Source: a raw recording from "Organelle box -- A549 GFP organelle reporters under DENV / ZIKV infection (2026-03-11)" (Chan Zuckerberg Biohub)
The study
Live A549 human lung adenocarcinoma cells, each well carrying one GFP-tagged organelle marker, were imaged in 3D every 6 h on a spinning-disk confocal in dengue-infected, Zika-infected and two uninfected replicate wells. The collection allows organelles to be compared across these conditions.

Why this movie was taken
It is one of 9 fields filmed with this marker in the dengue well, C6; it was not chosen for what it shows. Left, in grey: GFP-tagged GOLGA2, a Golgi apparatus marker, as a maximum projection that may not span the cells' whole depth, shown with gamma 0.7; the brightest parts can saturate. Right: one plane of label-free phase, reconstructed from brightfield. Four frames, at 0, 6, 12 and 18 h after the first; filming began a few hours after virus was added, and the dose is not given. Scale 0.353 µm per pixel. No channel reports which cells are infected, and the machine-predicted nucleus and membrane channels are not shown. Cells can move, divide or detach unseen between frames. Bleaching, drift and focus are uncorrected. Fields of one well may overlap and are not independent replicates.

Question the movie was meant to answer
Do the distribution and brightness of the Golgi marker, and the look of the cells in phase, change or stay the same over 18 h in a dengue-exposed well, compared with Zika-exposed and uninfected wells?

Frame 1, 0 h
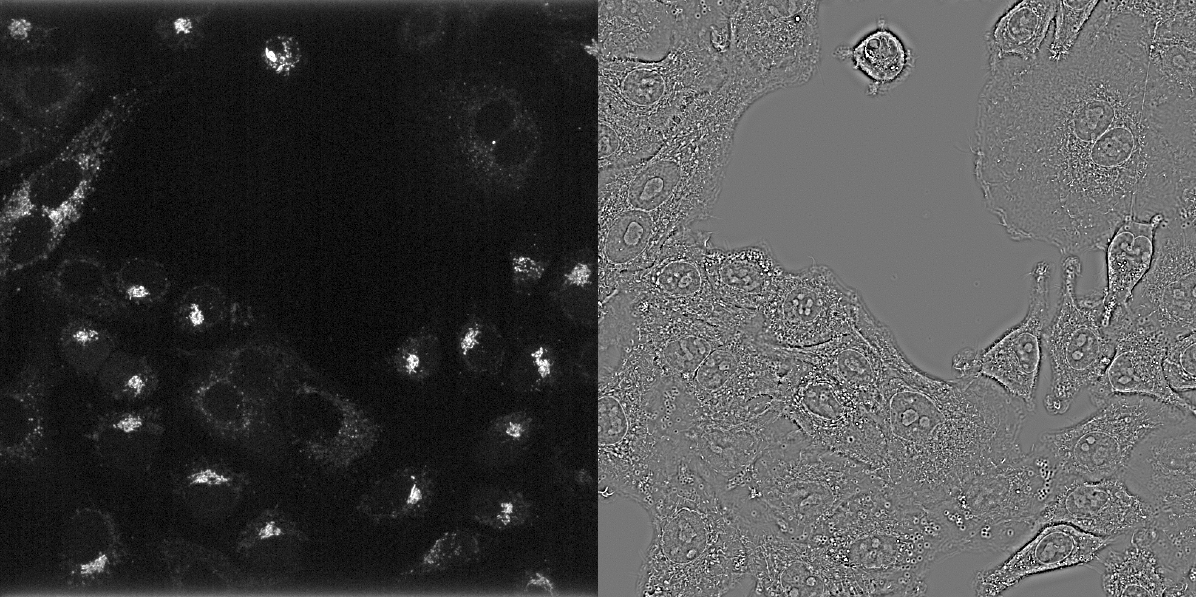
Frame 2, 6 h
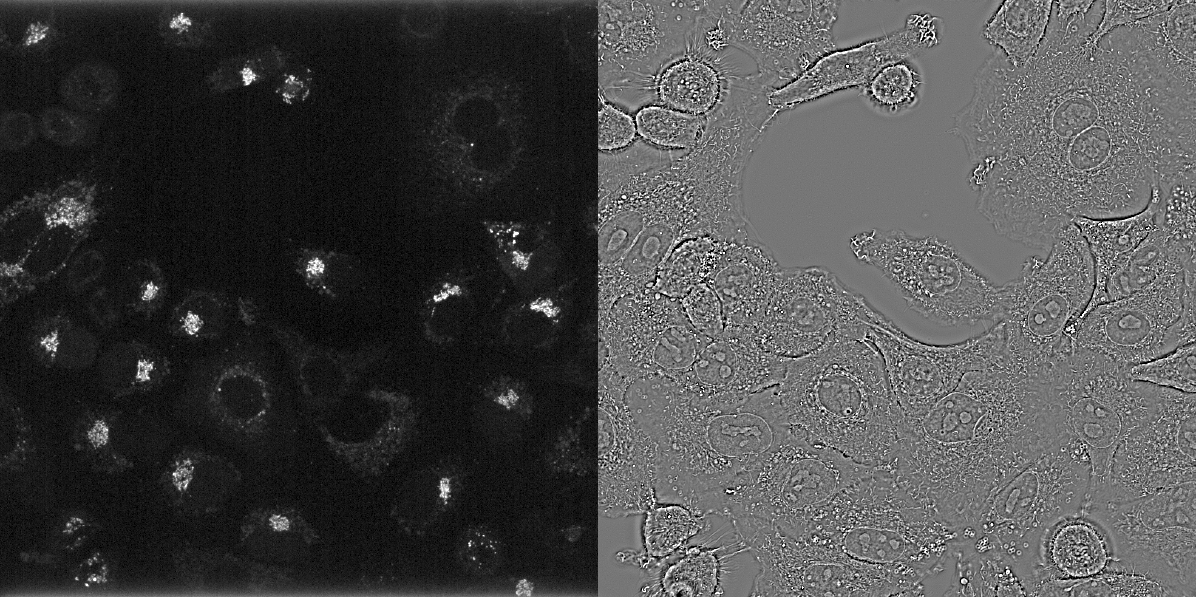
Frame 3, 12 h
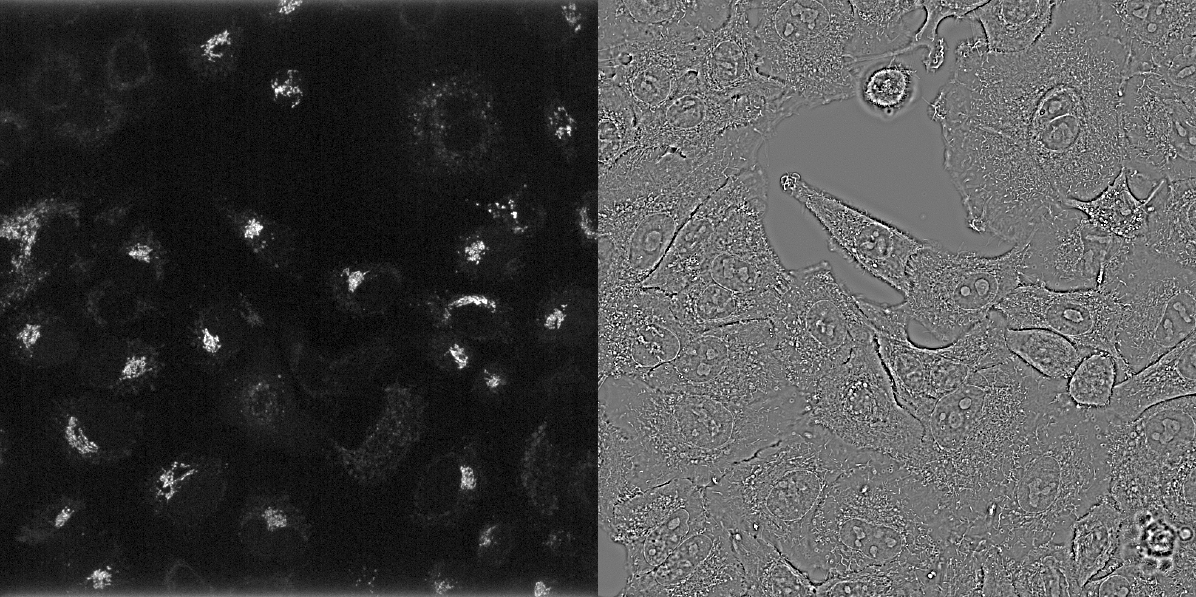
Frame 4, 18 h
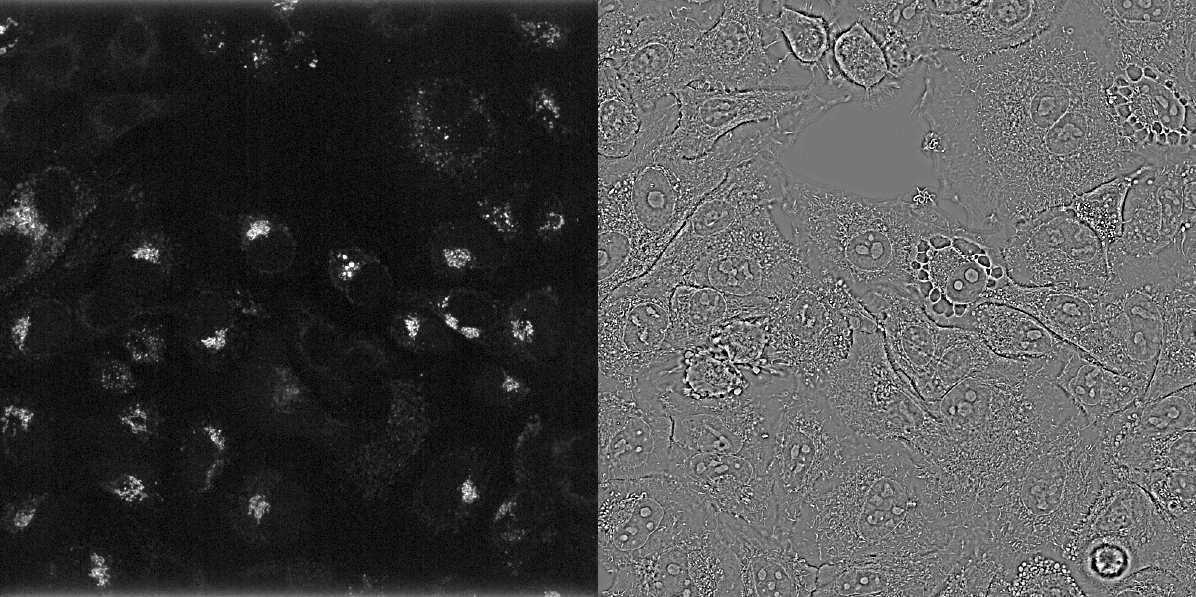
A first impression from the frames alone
A single ring of large vacuoles encloses the nucleus and Golgi in two still-spread cells. Seen: at 18 h both cells carry a necklace of large clear vacuoles around the nucleus, with GOLGA2 inside the ring and not visibly lining the vacuoles. Neither cell had such vacuoles at 12 h, so they formed within 6 h. Both cells stay flat, and the gap cell keeps clear nucleoli, so the cells are not collapsing. Known: swollen ER (paraptosis-like), stalled endosomes (PIKfyve or methuosis type) and macropinosomes all look like this in phase. Inference: the orderly ring suggests vacuoles that accumulate outside the juxtanuclear Golgi zone. The gap cell has probably just spread into open space, so edge-driven macropinocytosis competes with a viral cause.

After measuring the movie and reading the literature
Rings of clear vacuoles in dengue-exposed lung cells
At 18 h, two still-flat cells in one dengue-exposed field each show a wreath of large watery vacuoles around the nucleus and Golgi that was not visible in the imaged plane 6 h earlier; one more vacuolated cell is in another field of the same well and none was found in three Zika or uninfected fields, too few to link it to virus.

What cannot be tested here comes first: no channel shows infection, and there is no ER, endosome or uptake marker, second dengue well or other focal plane. The cause and the membrane source are therefore inference.

What is seen is clear. At 18 h two flat cells in this dengue-exposed field each carry a wreath of clear compartments about 4-5 µm across, with dark lumens and bright thin walls, around the nucleus and Golgi. Nucleoli stay crisp. The same places at 12 h show ordinary granular cytoplasm. The closed-compartment detector gave 0, 1, 2 and 13 hits over the four frames. As phase is a single plane, and texture sharpness drifts slightly, onset within 6 h is likely but unproved. The wreath is two deep in places in the right cell, which the image border partly cuts.

The bright Golgi mass lies inside. The first reader's 'not visibly lining' needs narrowing: in the gap cell, walls facing the Golgi carry more GFP than lumens (12 of 13 vacuoles, p 0.0012), whereas outward walls do not (5 of 13). In the right cell neither difference is significant. A Golgi-derived vacuole should be labelled all round, so this fits Golgi or cytoplasm pressed against the ring; but GFP is a depth projection and phase is not. The gap cell's Golgi also rounds into blobs, a single case.

The count is small: 3 vacuolated cells of roughly 115 in three dengue fields, 0 of roughly 110 in one Zika and two uninfected fields. The third cell, in DENV_0, is lopsided and untraceable to 12 h. By field, 2 of 3 against 0 of 3 gives p 0.40. The detector missed the third cell as a cluster, so its zeros are weak. Nothing here establishes a viral effect, and the Zika field's lack of rings counts against the nearest precedent.

Dengue-related ER swelling leads at about 35%, from analogy with Zika (PMC6971992). Endosomal or macropinosome swelling is nearly as likely: A549 undergo methuosis with jaspine B (abstract) and such vacuoles form quickly. Spontaneous or well-specific stress is equally open. A free edge alone does not explain the right cell, which has none visible. Droplets have bright lumens and are excluded.

No paper accompanies the record. My searches found Zika vacuolisation, and dengue vacuolisation in blood phagocytes, but not this geometry in dengue-exposed epithelial cells. Monel 2017 could not be opened, so earlier dengue reports remain possible. Counting all fields and the LAMP1 wells is the next test.

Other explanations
1) Endosomal or macropinosome vacuoles (methuosis or PIKfyve-type), virus-linked or not, about 30%. For: phase-lucent, can form in 13-80 min under MIPP and gain Rab7/LAMP1; A549 vacuolise under jaspine B and carry K-Ras G12S (abstract). Against: nothing measured; the free-edge version is weakened by the right cell, which has none, but the DENV_0 cell does border a gap. 2) Rare spontaneous, stress or well-specific vacuolisation without virus, about 30%. For: one well, 3 cells, no significance. Against: none found in 8 uninfected frames by an insensitive detector. 3) Artefact, under 5%: phase is one reconstructed plane, so ring shape is a section and earlier vacuoles could lie out of plane. Fine-to-coarse texture ratio fell from 1.78 to 1.73 (main) and 1.66 to 1.57 (DENV_0) between 12 and 18 h, a mild focus or texture change; but Zika fell from 1.73 to 1.62 without rings, and neighbours in the same frame look normal. 4) Lipid droplets: bright lumens, unlike these. 5) Apoptotic blebs: rounded debris looks different.

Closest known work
Nearest opened: PMC6971992 (opened, passages), a review stating that Zika induces extensive ER-derived vacuoles and paraptosis-like death, citing Monel 2017. Same: large vacuoles after flavivirus exposure. Differs: Zika; membrane shown by EM. Left as possibly new: the wreath enclosing the Golgi in rare dengue-exposed A549 cells; not a mechanism. Monel 2017, PMC5470047: tried, not in the open collection, so whether it tested dengue or A549 is unchecked. PMC7508361 (opened, passages): Zika-infected myoblasts, strong vacuolisation by EM at 48 h. PMC4329815 (opened, passages): phase-lucent macropinosome vacuoles, Rab7/LAMP1 positive. Not opened, abstracts only: PMC9555206, Zika vacuoles in neural progenitors; PMC8121593, dengue exposure vacuolises blood monocytic phagocytes; PMC9267113, jaspine B methuosis in A549.

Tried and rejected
Dark-lumen blob detector found the ring cells (8 neighbours versus at most 3) but also debris. Watershed diameters leaked and are not used. Sector coverage (24/24 and 19/24) was rejected because ordinary texture can satisfy it. Pooled wall-versus-lumen medians (16.9 vs 15.0; 21.3 vs 21.1) suggested no lining; the paired inner/outer test changed this for the inner rim. Bright-lumen droplet cells in uninfected wells were rejected as equivalents. The DENV_0 clump near x 460, y 250 was not counted: rough, possibly dying material; counting it would raise dengue to 4. Small dark vesicles in DENV_2 were not counted.

